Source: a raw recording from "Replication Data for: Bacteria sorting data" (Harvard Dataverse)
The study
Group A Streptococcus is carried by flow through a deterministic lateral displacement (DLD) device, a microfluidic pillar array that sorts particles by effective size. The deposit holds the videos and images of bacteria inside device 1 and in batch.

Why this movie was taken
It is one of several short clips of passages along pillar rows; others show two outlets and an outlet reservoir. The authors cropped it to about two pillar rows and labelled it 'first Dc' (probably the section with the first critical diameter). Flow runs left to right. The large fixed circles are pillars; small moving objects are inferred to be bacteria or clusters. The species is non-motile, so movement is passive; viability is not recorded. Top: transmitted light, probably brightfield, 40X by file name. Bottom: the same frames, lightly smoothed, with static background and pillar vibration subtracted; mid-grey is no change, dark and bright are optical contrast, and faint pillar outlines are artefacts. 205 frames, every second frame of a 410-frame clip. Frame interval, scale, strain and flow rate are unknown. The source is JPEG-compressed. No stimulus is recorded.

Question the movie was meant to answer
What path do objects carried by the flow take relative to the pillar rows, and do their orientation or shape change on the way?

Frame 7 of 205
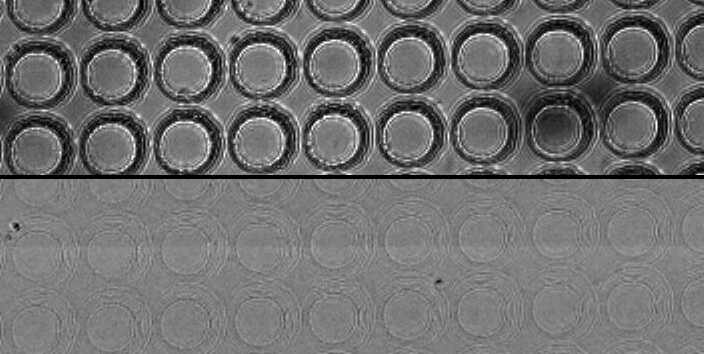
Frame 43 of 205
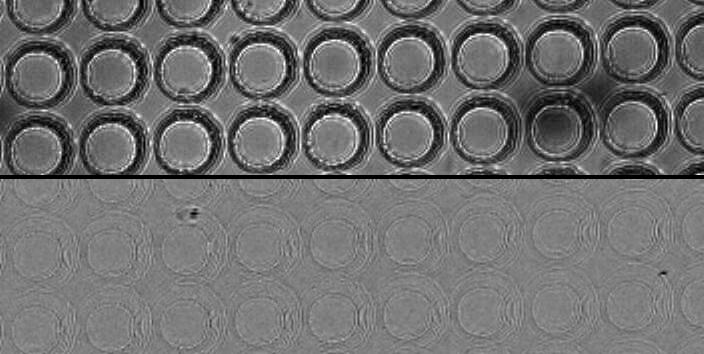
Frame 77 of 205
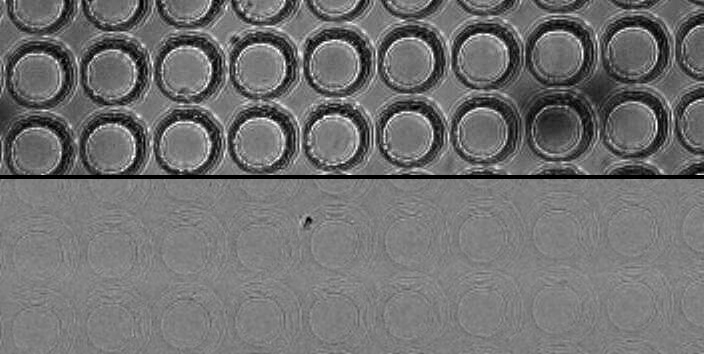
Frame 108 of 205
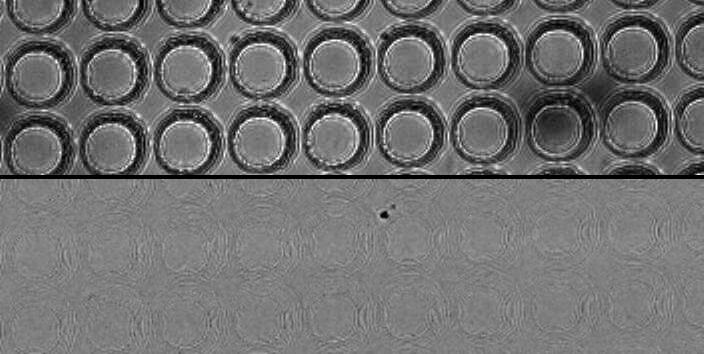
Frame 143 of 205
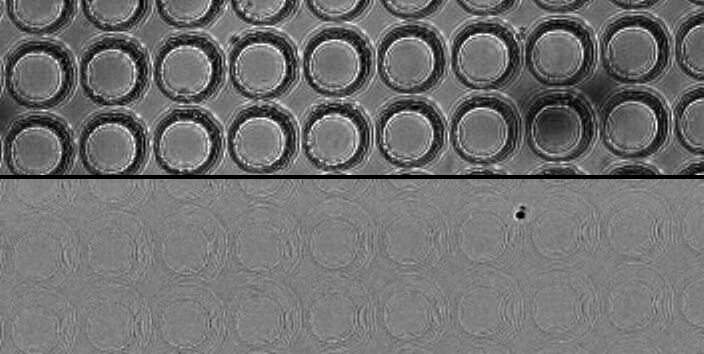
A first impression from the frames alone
One-off near-stall in a single gap, released without crossing the row. Frames and kymograph show the object lingering for about 20 frames in one gap after three posts passed at 15 to 16 frames each. It also dips slightly nearer the row than in its other gaps, then climbs the fifth post. Slow fluid between posts explains slowing in every gap but not why this one is so long. Inference: a slightly deeper excursion toward the near-stagnant region, brief surface contact or a flow pause. A near-critical object could be sampling the edge of the crossing streamline and being returned to its lane.

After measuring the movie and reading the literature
Bacterial clump slows against one pillar
In 1 of 40 passages between pillars, a clump of bacteria carried by the flow took about twice as long as usual, mostly while creeping up one pillar's upstream face, and then carried on in the same lane; why is untested.

The cause of this slow passage could not be tested: no bead tracers, treated surface, height information, uncropped field or second object on the same post was available. What can be shown is that the delay is real, where it happens and how unusual it is.

The larger clump of streptococci rides over each pillar of the upper row and dips a little in each gap. Its first three passages take 15-17 frames, the fourth 33, later ones 20-24 and the last at least 25. Segmentation settings do not change this, and the raw panel shows it.

The first reader's description needs correcting. The clump reaches mid-gap in the usual 7.5 frames and then needs 25.7. From about f74 to f89 it creeps up the upstream face of post 5 at near-constant distance from its centre. It never fully stops, turns early in the stall, and stays in its lane. Its dip was not exceptional: gaps 7 and 9 were at least as deep.

Most timing is ordinary fluid mechanics. In 5 of 5 objects from four movies, deeper dips go with longer passages (r -0.76 to -0.96), and a simple Stokes model with guessed post radius gives the same trend. An object close to the dividing streamline must slow near the next pillar's stagnation point.

One passage of 40 departs from this. Its climb lasts 2.63 times the object's median, against 0.78-1.35 in the other 39, and it takes 1.43 times the duration predicted from depth, against 0.84-1.15. At matched positions on the next pillar the clump moves at about half, or less, of its speed in gaps 5-9 over most of the climb. I infer transient retardation in contact or near-contact with post 5, at about 55%.

Several results weigh against this. It is a single event. Fits use seven points, and the weakest setting gives z 2.7. Low on the pillar, gap 9 was just as slow. A model case very near the dividing streamline can produce a similar asymmetry, although with a longer first half than seen. No tracer was detectable in f50-87, so a flow slow-down is not excluded; an object entering at f88-91 moved at its normal speed, but overlaps the stall by only four frames. Two-dimensional images hide any drift toward floor or ceiling.

The record does not mention it and the source paper could not be found. The nearest opened work is the post-collision model in PMC4985627; sticking is a recognised nuisance. What remains is one measured dwell excess in a familiar setting. The full 410-frame, uncropped recording and more passages of post 5 would decide it.

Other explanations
Pure dividing-streamline slowing, no surface effect (about 20%). For: the depth law holds; a model case very close to the dividing streamline (post radius 32) gives second/first ratios near 3, and dip depth is uncertain by about 1 px. Against: that case also lengthens the first half, here 7.5 frames like gaps 1-3; equal or deeper dips in gaps 7 and 9, and a 19.6 px dip by an object in 195409 (1.15 times its median), show no such slow climb.
Flow slow-down (about 10%). For: no other object was detectable in f50-87, though the same filter recovers faint objects before and after, so the main part of the stall is untestable; duration creeps up along the whole movie. Against: the object never stops; an object entering at f88-91 moves 3.3 px/frame, against 2.5-3.3 in its own later slow stretches, while the clump was still slow (1.9-3.7 px/frame near the top of post 5). Overlap only about 4 frames.
Orientation or height in the channel (about 15%). For: tail-down pose during the stall; 2-D images hide z. Against: gap 8 has the same pose with 14.7 frames in its second half; height would have to change for one post only.
Tracking, smoothing or subtraction artefact (<2%): visible in the raw panel as well. Taking every second frame and cropping cannot create a 17-frame delay; projection onto 2-D can hide a height change; cropping removes possible tracers.

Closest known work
Nearest opened: PMC4985627 (passages), hard-core post collision model in which a particle at the critical angle meets the next post head on. Same: bump geometry that puts a near-critical object near stagnation. Differs: millimetre beads under gravity, no dwell times in the passages read. Left as new: only one measured dwell excess of a bacterial clump at one post.
PMC5052630 (passages): separatrix, tumbling and orientation of red cells in DLD; no single-post stall in the passages read.
PMC13118485 (passages): cluster sorting by routing probability; coats channels to avoid sticking, so sticking is a recognised nuisance; no per-post kinetics in the passages read.
PMC7770818 (passages): review; critical diameter, separation of bacteria by chain length on a passivated surface.
PMC12177873 (passages): model where average velocity depends on particle size in a slanted array, with intermediate behaviour of critical particles.
PMC11946269 (opened): no match for the terms tried.

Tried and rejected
Dip depth as sole cause: underpredicts by about 10 frames. Dip as deepest of all: not so. Tracers during the pause: none in f50-87, left open. First automatic tracks of the two objects in 195409 failed and were redone. Tail-down pose as sole cause: gap 8 has the same pose without the delay. My earlier limit of 1.43 for the second/first-half ratio in other movies was corrected to 1.55 after re-fitting posts.

